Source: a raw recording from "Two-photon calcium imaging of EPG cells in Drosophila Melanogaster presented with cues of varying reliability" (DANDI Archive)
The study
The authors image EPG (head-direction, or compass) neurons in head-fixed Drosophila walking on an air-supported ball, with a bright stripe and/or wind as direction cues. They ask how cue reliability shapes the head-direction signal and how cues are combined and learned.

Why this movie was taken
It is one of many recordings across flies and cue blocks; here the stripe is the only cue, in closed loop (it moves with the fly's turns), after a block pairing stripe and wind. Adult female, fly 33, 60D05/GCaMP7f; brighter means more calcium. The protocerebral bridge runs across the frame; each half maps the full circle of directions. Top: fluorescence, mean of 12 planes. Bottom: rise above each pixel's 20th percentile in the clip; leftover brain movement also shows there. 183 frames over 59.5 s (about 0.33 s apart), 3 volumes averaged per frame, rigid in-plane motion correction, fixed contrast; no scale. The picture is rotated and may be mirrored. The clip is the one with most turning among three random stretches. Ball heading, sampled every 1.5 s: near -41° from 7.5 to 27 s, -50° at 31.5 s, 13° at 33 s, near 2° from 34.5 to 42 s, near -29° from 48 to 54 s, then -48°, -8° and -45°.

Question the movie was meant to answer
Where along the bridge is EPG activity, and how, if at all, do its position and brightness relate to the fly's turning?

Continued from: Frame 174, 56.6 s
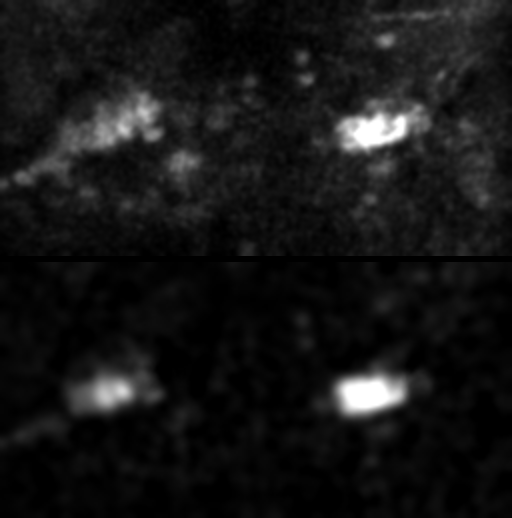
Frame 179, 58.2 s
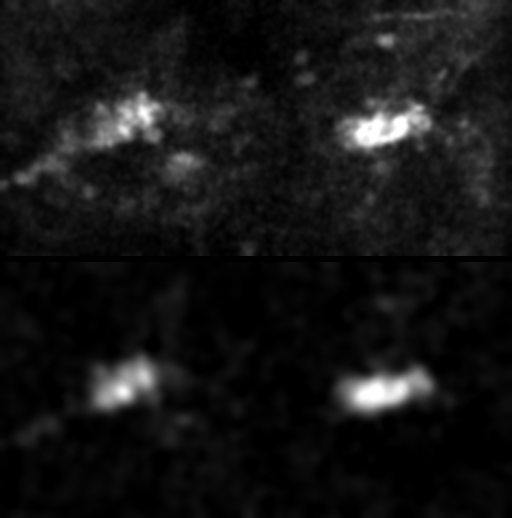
The compass holds its backward position briefly, then rotates forward again as the fly turns back. Until about 57.2 s EPG terminals nearest the midline in the brighter arm stay above the display limit, while the outer side of the other arm begins to fade. From 57.5 s activity moves forward in both halves: the leading compartment of the brighter arm climbs from faint to strong as the innermost terminals dim, and in the other arm an inner compartment rises to nearly match its neighbour. Labelled structures nearby stay steady. The shift is probably half to one glomerulus, close to the 0.8 expected from heading falling from -8° at 57 s to -45° at 58.5 s.

PEN input, now favouring the opposite direction, probably drives this, so three successive turns now fit the heading link.

The brighter arm weakens while the other slightly strengthens. The surge I read at 56.6 s may therefore partly reflect bump position among unequally bright glomeruli, rather than extra drive.

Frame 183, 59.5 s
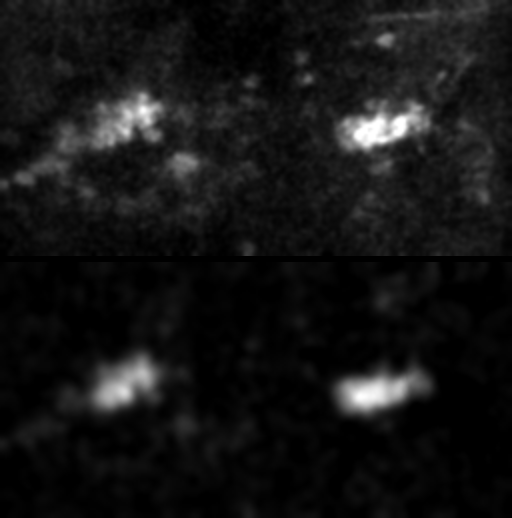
The compass finishes its forward rotation as drive eases, then slips part of the way back. Until about 58.8 s the trailing EPG terminals of the brighter arm dim while its leading compartment holds. In the other arm, the inner side becomes the peak, with a faint tail toward the midline. By 59.2 s the brighter arm is weakest. At 59.5 s activity rises again on the trailing side of both arms, toward the midline in one and away from it in the other, as the leading compartment of the brighter arm fades. This is probably about half a glomerulus. Faint changes in neighbouring structures mean movement may add a little.

The first phase fits the turn to -45° at 58.5 s. No later heading is given, so the backward lean could be a new turn, drift or stripe correction.

Across the clip, bump position follows heading whenever the bump is strong and wanders mainly when it is weak and heading is steady. Brightness follows turning too: the summed rise is about twice as high in 1.5 s intervals with turns of at least 7° as in those with 3° or less, though it lags and has exceptions.

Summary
EPG neurons hold heading as one activity bump on the ellipsoid body ring, copied into both bridge halves, where the two peaks move together throughout. Recurrent excitation and broad inhibition keep it compact; PEN input should rotate it and stripe-responsive ring neurons anchor it. These partners were not imaged.

The bump nearly faded at 2.0 s, recovered by 2.9 s as the fly began to turn, swung back at 5 s and moved forward at 5.6–9 s (away from the midline in the brighter arm, toward it in the other). It weakened and wandered from 10 to 26 s while heading stayed near -41°. At 27–28 s turning resumed, and it surged and swung back one to two glomeruli. It then went forward (31.7 s), backward with the large turn (32–34.7 s), faded by 38.6 s, and moved forward with one slip back (39.6–49 s). After near silence at 53.9 s it re-formed further back, widened forward, swung backward (56.6 s) and returned forward (58.2–58.8 s) as heading reversed repeatedly, before a final partial slip back.

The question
Largely answered. EPG activity occupies matched positions in both halves, and falling heading moves it forward, rising heading backward (5–8, 27–28, 31.7, 32.4, 43.2, 44.8, 47.7, 55.9, 56.6 and 58.2 s). Across the clip position and heading correlate at about -0.8. When the bump is strong, its shifts are near one glomerulus per 45°.

The exceptions are two episodes in which the bump ran more than one glomerulus beyond the sampled turn (from 8.5 s and from 48 s) and stayed displaced, or wandered, at steady heading until drive was weak or returned.

Brightness also follows turning: the summed rise averages about twice as high in 1.5 s intervals with turns of at least 7° as in those with 3° or less. In other work the EPG bump's height, not its width, varies with turning speed [PMC5440168]. Here 1.5 s sampling without walking speed cannot separate turning from walking.

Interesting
1. The compass slips ahead of heading at the end of two turns, stays off while the fly is still and activity is weak, and recovers its earlier offset when drive returns (27–28 and 54–55 s). Strong drive may let the stripe re-anchor it. Moderate confidence in the offset change, low in the cause, since a brief turn could be missed. Test: relate bump strength to offset with continuous heading, with and without the stripe.

2. During the lull a weak rear patch appeared beside the forward one (50.7–52.3 s), and the strong bump then re-formed there, near where it sat at a similar heading at 31.7 s. The compass may jump between an internally held direction and one set by the stripe. Low confidence: one event, with a small focus change. Test: record EPG voltage during such lulls and remove or displace the stripe then.

3. The bridge halves change unequally: the brighter arm surges whenever the bump sits backward (5, 32.4, 44, 56.6 s). Its share is as high when the bump is further back and the fly is still (35–40 s), so unequal glomeruli explain this better than turn direction; other work found no difference in EPG bridge activity between ipsilateral and contralateral turns [PMC5440168]. Test: normalise each glomerulus and compare opposite turns at matched bump positions, imaging PEN neurons too.

